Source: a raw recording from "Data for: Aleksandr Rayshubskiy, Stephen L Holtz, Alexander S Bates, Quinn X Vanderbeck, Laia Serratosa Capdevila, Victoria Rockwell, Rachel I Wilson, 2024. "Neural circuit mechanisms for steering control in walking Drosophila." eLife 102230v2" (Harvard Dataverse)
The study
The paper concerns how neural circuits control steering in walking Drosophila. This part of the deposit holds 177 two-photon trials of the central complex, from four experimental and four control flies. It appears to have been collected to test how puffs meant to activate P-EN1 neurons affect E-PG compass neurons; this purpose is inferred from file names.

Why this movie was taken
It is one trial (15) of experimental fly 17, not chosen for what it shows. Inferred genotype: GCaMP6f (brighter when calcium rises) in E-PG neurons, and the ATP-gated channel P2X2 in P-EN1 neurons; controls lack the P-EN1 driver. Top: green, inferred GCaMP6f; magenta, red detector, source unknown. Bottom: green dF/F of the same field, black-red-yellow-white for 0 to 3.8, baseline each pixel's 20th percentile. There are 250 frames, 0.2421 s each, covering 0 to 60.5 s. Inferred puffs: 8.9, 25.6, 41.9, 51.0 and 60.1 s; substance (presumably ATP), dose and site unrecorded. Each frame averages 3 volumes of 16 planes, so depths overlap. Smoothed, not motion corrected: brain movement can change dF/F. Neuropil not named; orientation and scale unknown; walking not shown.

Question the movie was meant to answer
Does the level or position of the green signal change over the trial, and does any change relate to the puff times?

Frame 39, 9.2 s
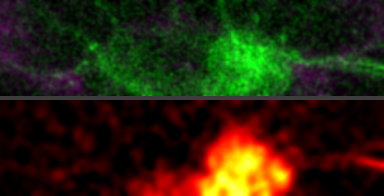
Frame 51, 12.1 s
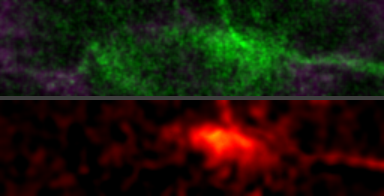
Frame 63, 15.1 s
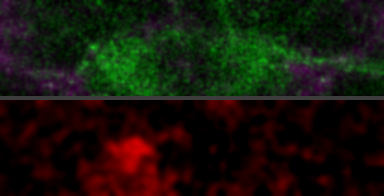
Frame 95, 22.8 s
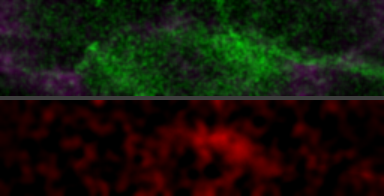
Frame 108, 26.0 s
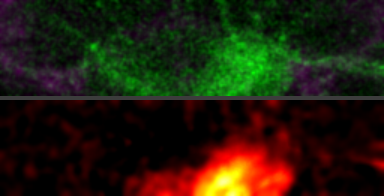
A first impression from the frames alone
After being displaced, the bump may return toward its pre-puff position. Frames: before the first puff the bump is at the apex and the non-recruited flank (7.8-8.5 s); after the puff it climbs to the shoulder (12.1 s) and is on the non-recruited flank at 15.1 s. Before the second puff, activity last peaked around the apex (24.1 s) before fading; the response reaches the apex at 29.4 s. Before the third, weak calcium lies at the apex and opposite flank; activity is on that flank and weakly across the apex at 45.2 s. Inference: this could be a restored heading estimate, through a corrective turn or input that still encodes the old heading, rather than a fixed path. The fourth puff is a poor test because pre-puff activity was faint. The notes propose a fixed path and do not test return against starting position.

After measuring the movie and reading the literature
Compass bump's return after displacement: chance-level here
After a puff shoves a fly's internal compass signal to a new direction, it came back near its start after 10 of 15 testable puffs, but about 9 would be expected by chance, and the source paper already reports and explains such returns using walking data.

Fly compass neurons hold one bump of activity that marks heading. A puff that excites P-EN1 cells should shove it elsewhere. The first reader saw that after three puffs the bump later lay near where it had been, and proposed a restored heading.

The evidence against comes first. Over four movies and three flies, 15 puffs had a clear pre-puff bump and a jump above 60 deg. A sustained return followed 10 of them; 9.3 would be expected by chance (p = 0.46). Distance from start to later position was no smaller than when puffs were shuffled within a movie (95 against 100 deg, p = 0.23), and a second estimator agreed. In the movie in question, the single puff with a clear start shows no sustained return.

What is seen: displacement is real. All four followed puffs drive the bump to the lower right flank (+134 to +149 deg). In the other experimental movies the median jump is 104-139 deg, against 4 deg in the one control movie measured. Motion is negligible in the main movie. Puff 2 gives the one good near-return: the bump was near -10 deg about 2 s before the puff and reached -11 deg at 30.5 s. But just before the puff it was at the noise limit. After puff 1 it fell to +18, turned back to +97 and reappeared weakly near -110, from a start of -64. Before puff 3 there was no measurable bump, so return is undefined.

The null is weak. Starts are clustered within movies and simulated power was 36-49% if 40-50% of trials return. So return to a goal is neither shown nor excluded here. Walking is not shown, and no test of turning, immobilisation or visual feedback could be run. Depth averaging and the cropped ring bottom can distort angles and may turn a glide into an apparent jump.

The source paper already contains the idea. It states that the jump is followed by a compensatory turn which returned the bump in 40% of trials, with turns in the matching direction, and cites an earlier report of such turns. Its Methods explain the clustered starts: puffs were hand-timed to give large jumps; they also report 35% return in the few control jumps. It analysed only trials with a stable bump beforehand, a criterion that puffs 2 and 3 would probably fail (inference).

Verdict: frames mostly as described, one of three a near-return, interpretation undecided from these pixels, and the phenomenon published in the source. The only leftover is fly 23's apparently long-way return (2 of 5 puffs, one fly, cropped ring), which I rate unlikely to hold.

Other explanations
Probabilities are for the main account of this movie and sum to 1 with the 50% for chance crossing.

1. Corrective turn to a stored goal: 25%. For: paper, return in 40% of trials with turns in the right direction. Against: no excess here (10 of 15 against 9.3 expected); the paper's controls that jumped returned 35% of the time.

2. Fixed path to a preferred site regardless of start: 15%. For: fly 17 puffs 1, 2 and 4 descend to about -11 to +30. Against: puff 3 ends at -70 to -97, and fly 19 end points are widely spread. Clustered starts make this hard to separate from return.

3. Compass re-anchored by input coding the old heading, without a turn: 5%. Not testable without walking data.

4. Decay of the evoked response, unmasking weak ongoing activity: 5% as the main account, but plausible for the left-flank activity after puffs 1 and 3, which is weak (peak dF/F 0.5-0.9) and appears as a jump.

Motion: brain shift SD about 0.1 px in the main movie; not the cause. Larger in fly23 (p95 1.3 px), still small against the ring.

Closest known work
PMC12279373 (opened in passages): the source paper and nearest known. Same: PEN1 stimulation, E-PG jump, return in some trials. Differs: it has walking and DNa02 recordings and selects stable pre-puff trials; I have fluorescence only and no selection by stability. Nothing is left as new in the finding itself.

Green et al. 2019: cited there as the earlier report of PEN1 stimulation and compensatory turns. An id recalled from memory was tried and was not in the open collection; known only through the citation.

PMC10881393, PMC10881397 (abstract openings only, not opened): goal-to-steering circuits; mechanism.

PMC5440168 (abstract opening only, not opened): angular velocity integration; no test of return in the part seen.

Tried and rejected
- Motion: no drift that could explain the bump.
- Two estimators, several windows, within-movie permutation: no specific return.
- Synthetic positive control: power 0.99 if all trials return, 0.49 at 50%, 0.36 at 40%.
- Any passage within 30 deg: own start 83%, another puff's start 84%, any angle 73%; uninformative.
- First count of 12 of 18 dropped: it included puffs with no clear start and one whose start was the evoked site. Recount 10 of 15; of these, fly23 47.6 s at 1.5 s is probably a remnant of the evoked movement rather than a return.
- fly19_trial11 as a no-puff baseline: unusable.
- Projection and averaging: each frame averages 3 volumes and all depths, the bottom of the ring is cropped, and bump angle near +/-180 is biased; wedge baselines are 20th percentiles. These could shift angles and hide brief movements, and make an apparent jump (as at 14.5-15 s) from a bump passing through the cropped arc. They would not create the puff-locked displacement, which is nearly absent in the control with the same processing.

